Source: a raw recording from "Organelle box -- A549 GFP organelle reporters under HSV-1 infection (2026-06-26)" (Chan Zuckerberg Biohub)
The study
Live A549 human lung adenocarcinoma cells, each well carrying one GFP-tagged organelle marker, are left uninfected or given mCherry-tagged herpes simplex virus 1 (HSV-1) at MOI 3 and imaged by spinning-disk confocal every 3 h.

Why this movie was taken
It is one field of well C5 (virus added), one of 32 infected fields with this marker, alongside 9 uninfected fields from well A5; the collection allows organelle reporters to be compared with and without virus. Nobody chose this field for what it shows. Top left: GFP-tagged G3BP1 (stress-granule marker), a maximum projection that may not span the cells' whole depth. Top right: label-free phase reconstructed from brightfield, one plane. Bottom left: the virus's mCherry, which fills infected cells, one plane. Bottom right: Hoechst (DNA), one plane. Seven frames, at 0, 3, 6, 9, 12, 15 and 18 h after virus addition; 0.352 µm per pixel. Fluorescence is shown at gamma 0.7 with fixed contrast; the brightest parts can saturate. Bleaching, drift and focus are uncorrected. Cells may move, divide or detach unseen between frames.

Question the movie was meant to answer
Do the G3BP1 signal, viral mCherry, cell shape and nuclear DNA stain change over 18 h after virus is added, and if so when and in which cells?

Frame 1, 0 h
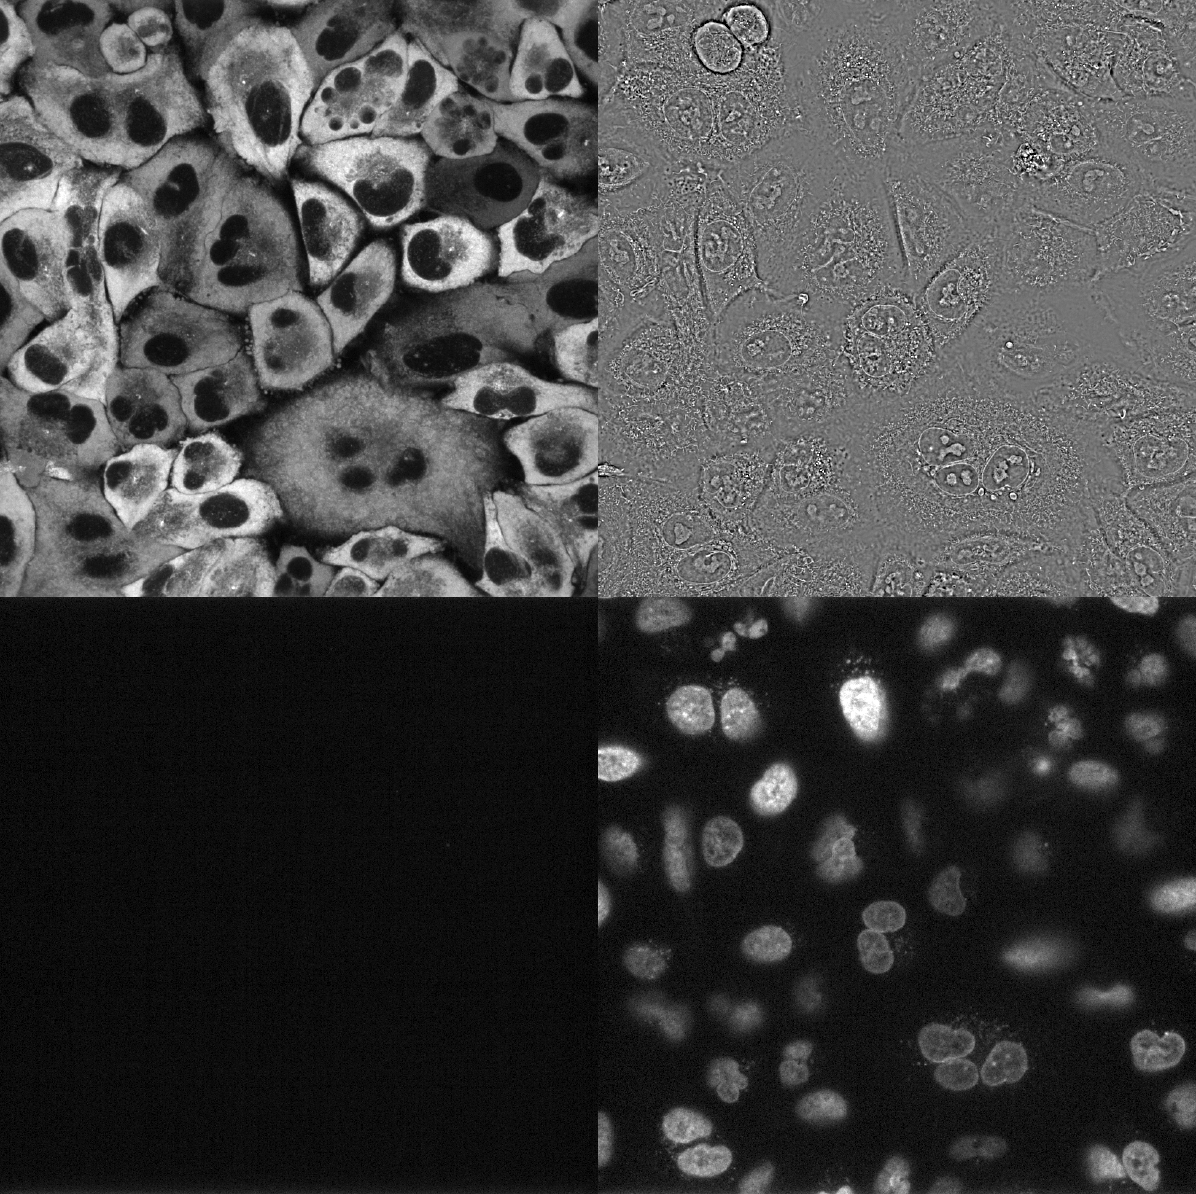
G3BP1 is an RNA-binding protein that normally stays dispersed in the cytoplasm. When translation initiation stalls, for example after PKR senses viral double-stranded RNA and phosphorylates eIF2α, G3BP1 binds the released mRNA and condenses with it into stress granules. In other work, HSV-1 restrains this response: ICP34.5 restores eIF2α, Us11 blocks PKR and vhs degrades mRNA (PMC12011305, PMC11083458). The experiment tests which side prevails in A549 cells as the virus, which replicates in the nucleus, takes over.

At 0 h the cells look essentially unstressed. G3BP1 is smooth through the cytoplasm and excluded from nuclei, with only a few small specks that need not be stress granules; uninfected cells carry similar specks. Its level varies widely between neighbours, probably from uneven reporter expression. Viral mCherry is at background, as expected before viral genes are expressed.

The epithelial cells are spread and nearly confluent, and phase shows clear nuclear outlines and nucleoli. The population is not uniform even before infection. Many cells have lobed or multiple nuclei, including a giant cell with a nuclear cluster, and some have several round G3BP1-free compartments, only some of which clearly match DNA. This suggests earlier failed divisions or missegregation. One rounded, touching pair near the top has small, lobed DNA masses no brighter than the brighter neighbouring nuclei; it could be dying or have just divided abnormally. None of these features can later be credited to HSV-1.

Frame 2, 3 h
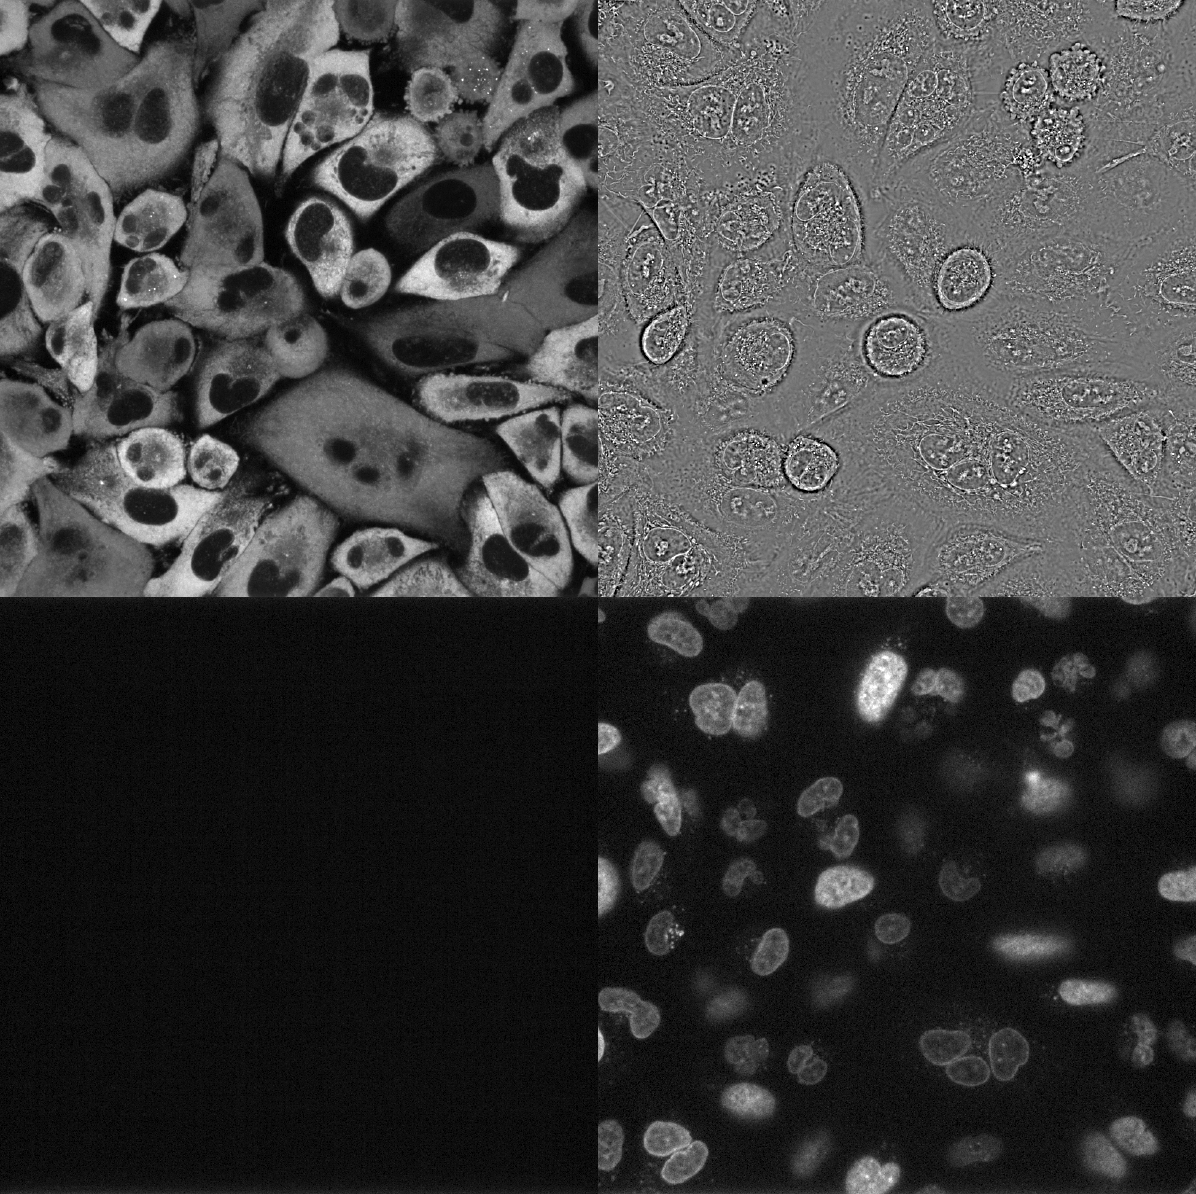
A subset of cells is losing its spread shape before viral mCherry is detectable, while most of the cytoplasm still shows no strong stress-granule response. In the centre, a binucleate cell and its elongated neighbour have drawn into rounded bodies with strong phase rims, and dark gaps separate formerly touching cells. Three cells near the upper right are now compact and rough-edged. Their nuclei remain lobed without condensed mitotic chromosomes, so weakened adhesion or contraction fits better than division. The giant multinucleate cell stays spread.

G3BP1 remains mostly diffuse. A few sharp specks in two compact cells on the left and one spread cell near the upper right could be early granules, but specks existed at 0 h.

Background mCherry does not exclude viral entry or early gene expression, because the reporter must still accumulate and mature. Uninfected fields stay flat at the same time, with no comparable wave of rounding, so an early effect of the virus or its inoculum is more likely than imaging stress, although those wells began sparser. The rounded pair near the top is no longer visible there; it may have detached, moved or spread again.

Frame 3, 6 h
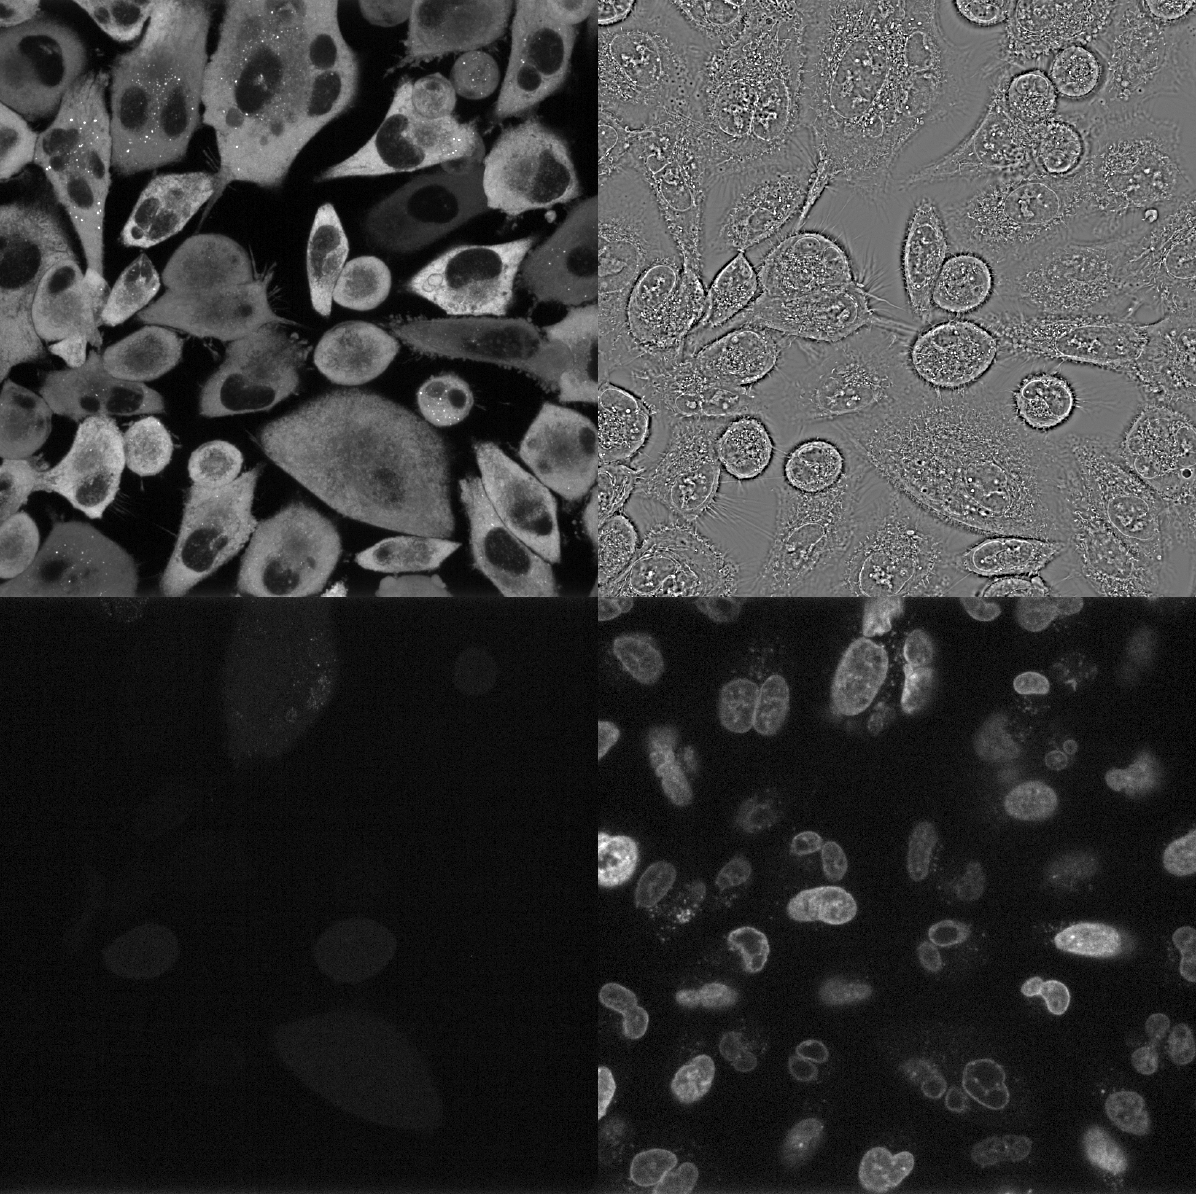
HSV-1 gene expression is now detectable in a few cells, and the epithelial sheet is coming apart more widely. Faint mCherry fills the giant multinucleate cell, a large cell near the top, two compact oval cells (one central, one to its left) and a small round cell at upper right. In the giant and oval cells, Hoechst now outlines hollow-looking nuclei; this fits viral replication compartments pushing host chromatin outward (PMC6832731), though focus could contribute.

The giant cell has begun to retract. Many neighbours without clear mCherry have too, leaving wide gaps and thin retraction fibres, while uninfected cells spread over more of the dish in the same hours. Several of these rounded neighbours, including a domed binucleate cell left of centre and a round cell beside the giant, have mCherry just above background and already show hollow nuclei. They are probably infected but only beginning to make reporter.

G3BP1 puncta are now clearer, probably stress granules, in an elongated cell and its binucleate neighbour at upper left and in a rounded cell right of centre. These lack clear mCherry, whereas the giant and oval cells stay diffuse. Viral suppression could explain this, but the mCherry-positive top cell also has many fine puncta. Weaker nuclear exclusion in the giant cell may simply reflect cytoplasm projected over its nuclei.

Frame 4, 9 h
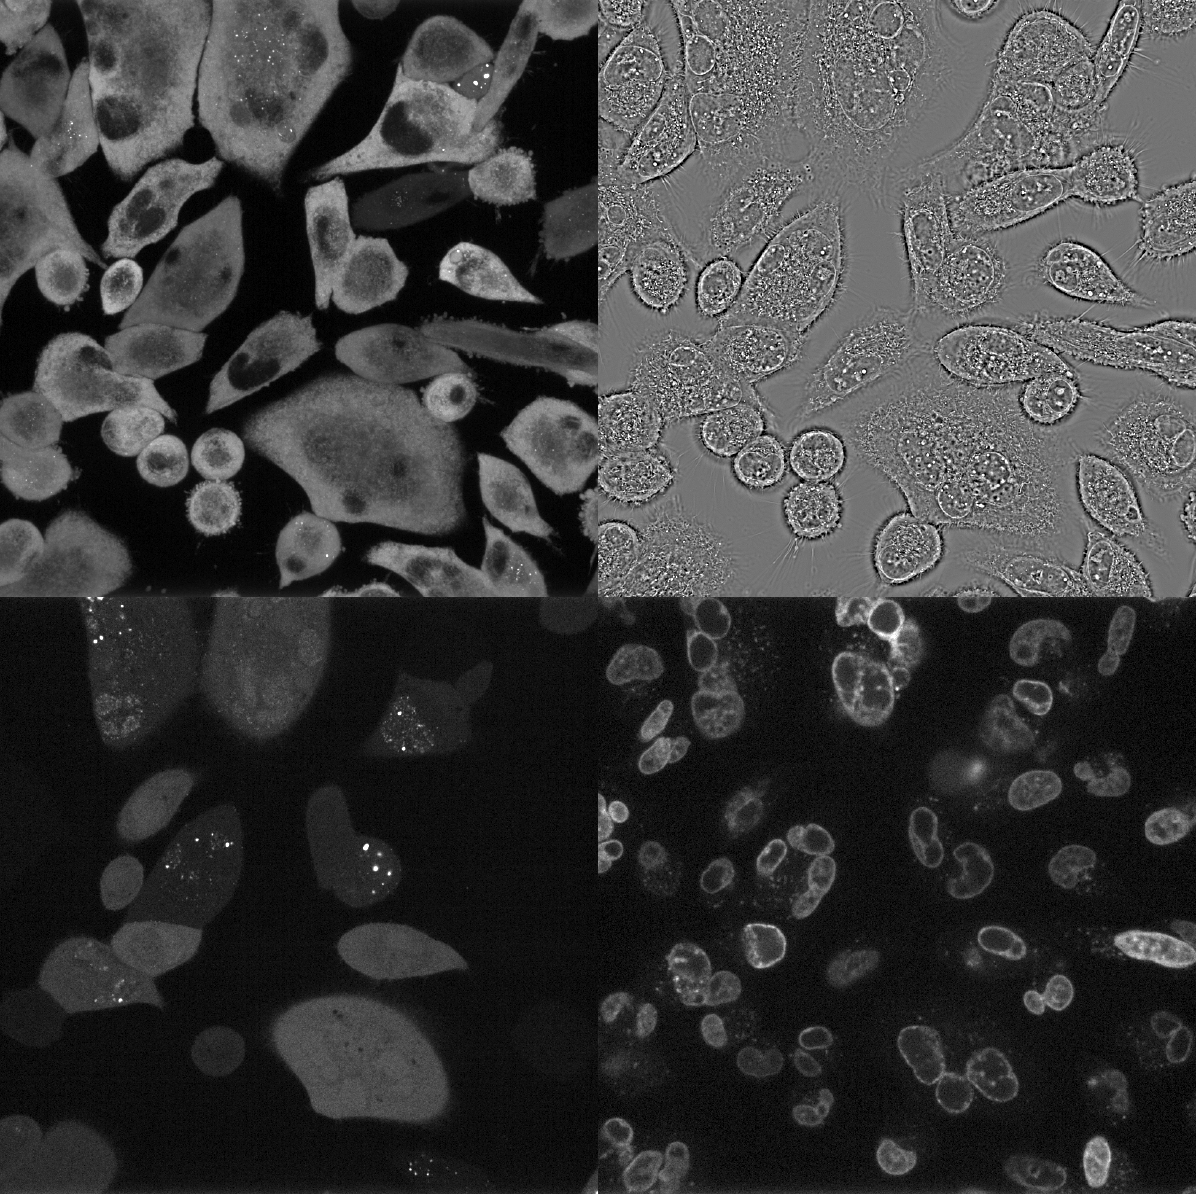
HSV-1 gene expression has accelerated: mCherry now marks more than half of the cell area, against about a sixth at 6 h, and has strengthened in those positive earlier. DNA is reorganising too. The giant cell and both oval cells have clear Hoechst rims around dim interiors, consistent with expanding replication compartments, while a central mCherry-negative neighbour keeps more uniform DNA. Bright mCherry specks in several weaker cells lack matching G3BP1 puncta, so they are not stress granules; uninfected cells have none, so autofluorescence is unlikely. In the upper-left cell one cluster lies over a nucleus, whereas others could be reporter in vesicles.

Some infected cells have probably fused. Left of centre, the domed binucleate cell and the cell beneath it, separate at 6 h, are now one spread cell with about four nuclear profiles and no internal boundary. The upper-left binucleate cell has also become a larger multinucleate one. HSV-1 glycoproteins can fuse cells, though overlap could hide a boundary. A round cell above the giant has re-spread while gaining mCherry, so rounding is reversible.

G3BP1 has not condensed broadly. The upper-left cell lost its bright puncta as mCherry appeared, but the rounded cell right of centre largely lost its own without detectable mCherry and the top cell kept its puncta. Reporter level and granule loss are not simply linked.

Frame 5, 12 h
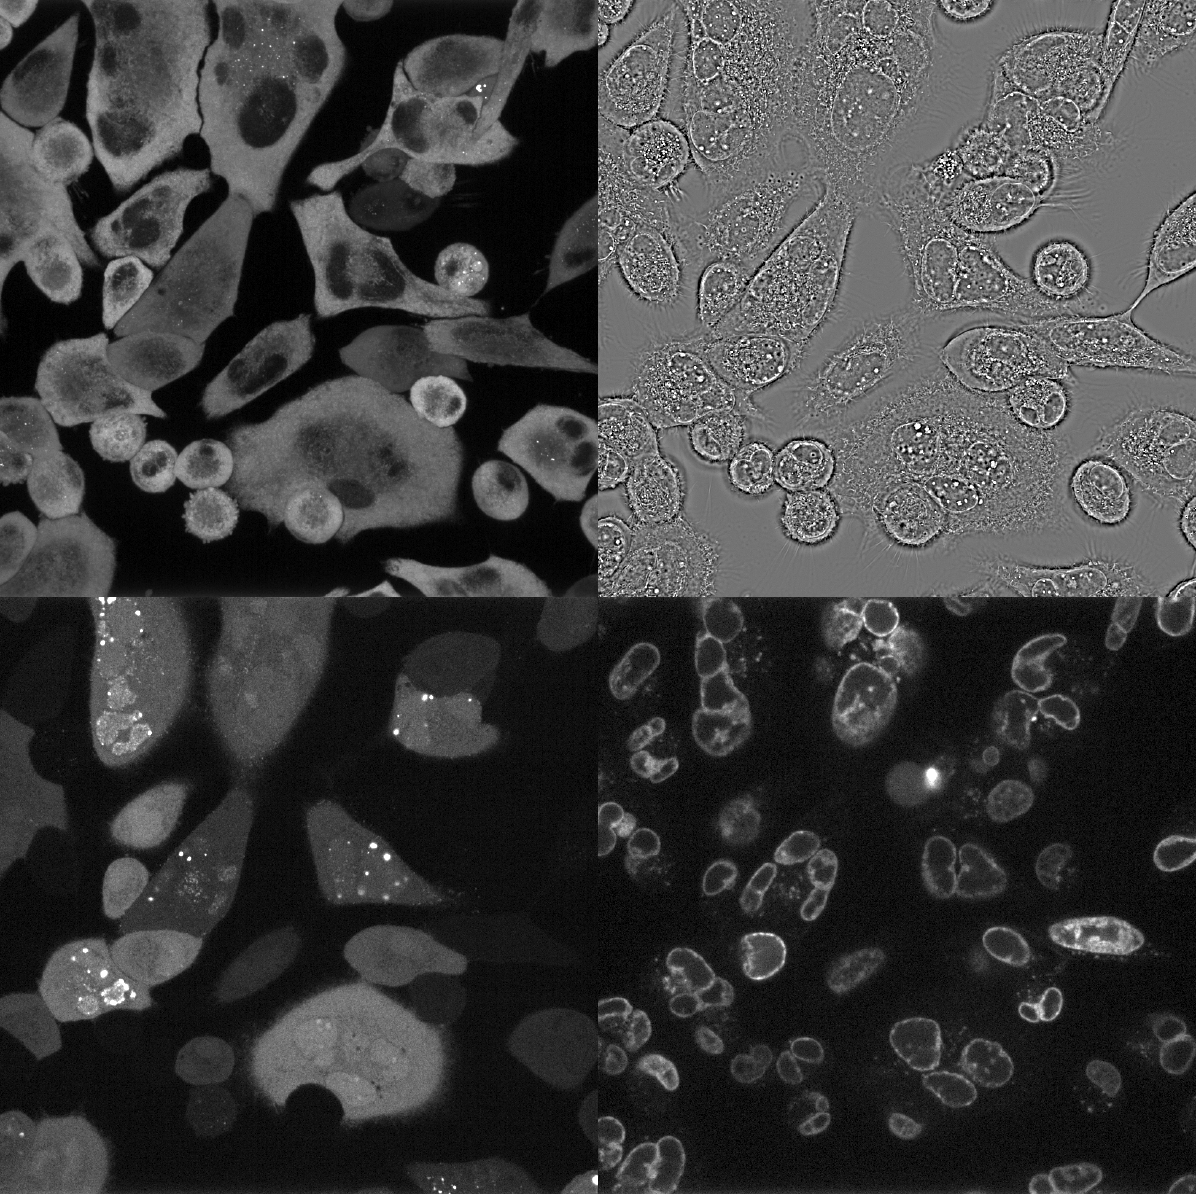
HSV-1 expression is spreading to more cells and deepening in those already infected. mCherry has strengthened in the giant cell, the left oval cell and the top cells, and is newly faint in the central cell that was negative at 9 h. In the giant cell it is now about a third brighter over the nuclei than in the cytoplasm. Two mCherry-positive neighbours above it have probably fused. The boundary between them at 9 h is gone, leaving one spread cell with two adjoining, hollow-rimmed nuclei. HSV-1 glycoproteins can drive such fusion (PMC10892784), though overlap or an unseen bridge remains possible.

The mCherry specks have grown into clusters in the upper-left and left cells. In the upper-left cell the largest clusters lie within the Hoechst rims, which points to viral reporter accumulating in nuclei, although scattered specks elsewhere could still be vesicles.

G3BP1 still does not condense broadly. Clear puncta persist in the top cell and in a nearly mCherry-negative cell right of centre that has rounded up, so stress and rounding do not require strong reporter. Both oval cells' G3BP1 has dimmed. Bleaching is an unlikely cause, since uninfected cells barely fade, so host shutoff, protein loss or thinning fits better.

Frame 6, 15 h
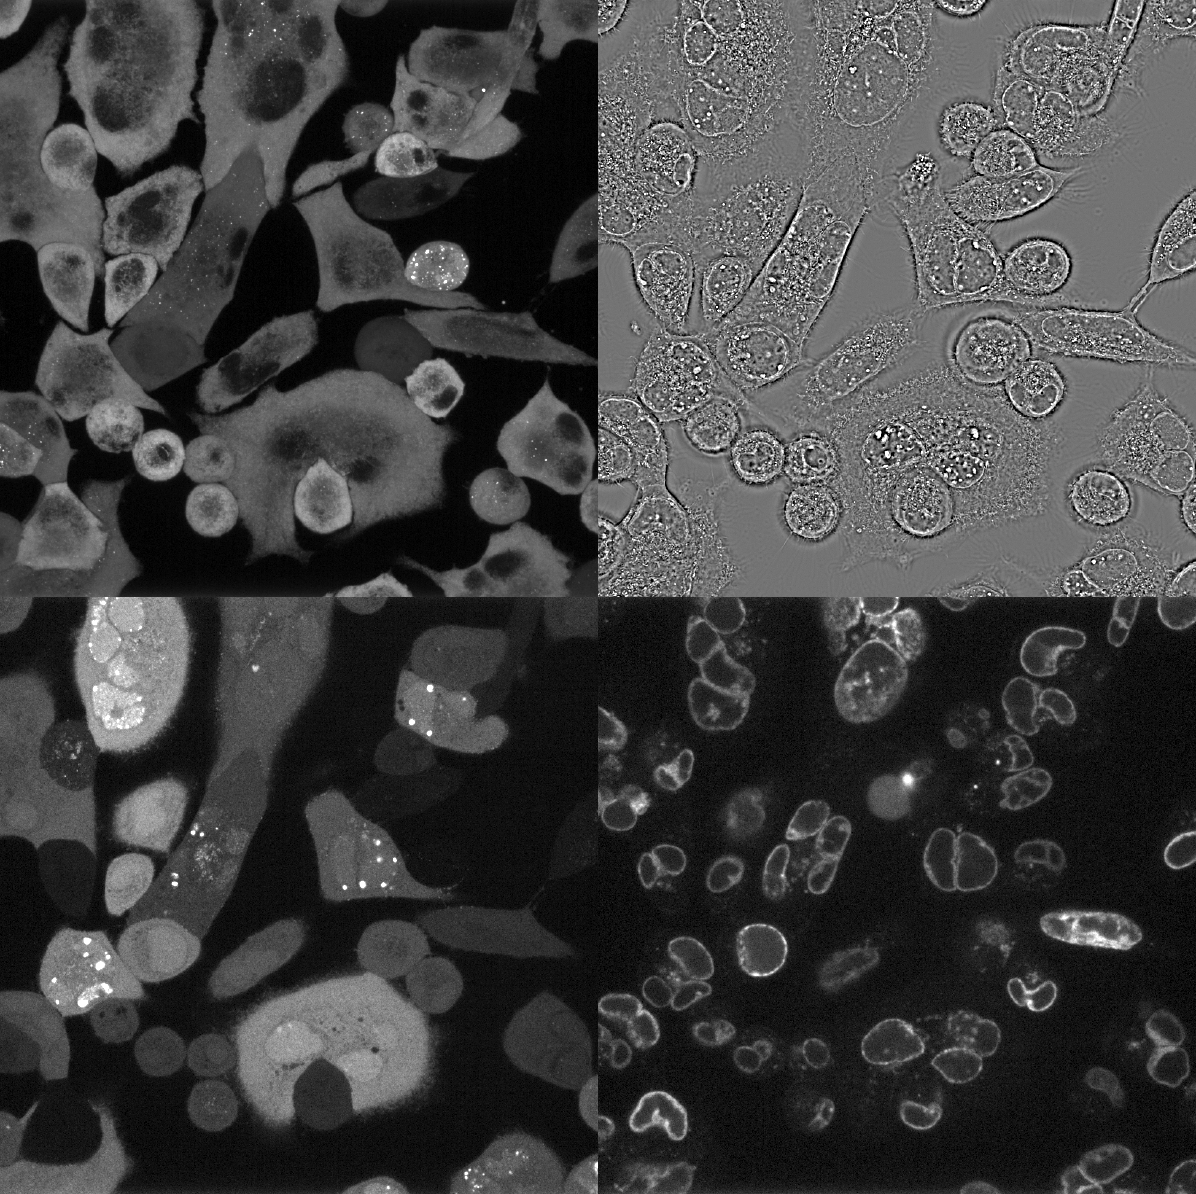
HSV-1 expression is now late and nearly universal, with reporter detectable over about 95% of the cell area. mCherry has risen sharply in the giant and upper-left cells and strengthened in the small round cells beside the giant, some of them newly positive. In the giant and upper-left cells reporter stays brighter over nuclei than in the cytoplasm, and phase shows many new refractile bodies over the giant cell's nuclei. This suggests nuclear remodelling, although vacuoles over the nuclei could contribute. In the elongated cell right of centre, chromatin is coarse around dark voids as mCherry rises, consistent with growing replication compartments.

Stress granules remain the exception. The rounded cell with puncta at 12 h now has more and brighter ones, with mCherry only just above background. The long multinucleate cell left of centre has gained scattered fine G3BP1 puncta while clearly mCherry-positive, so reporter expression does not exclude condensation. Both oval cells stay diffuse but have dimmed strongly, beyond most neighbours. Uninfected cells keep their G3BP1 level, so host shutoff or protein loss is more likely than bleaching, and thinning cannot easily explain the right one, which has rounded up.

Rounding remains reversible: the mCherry-dim cell on the giant is becoming angular again.

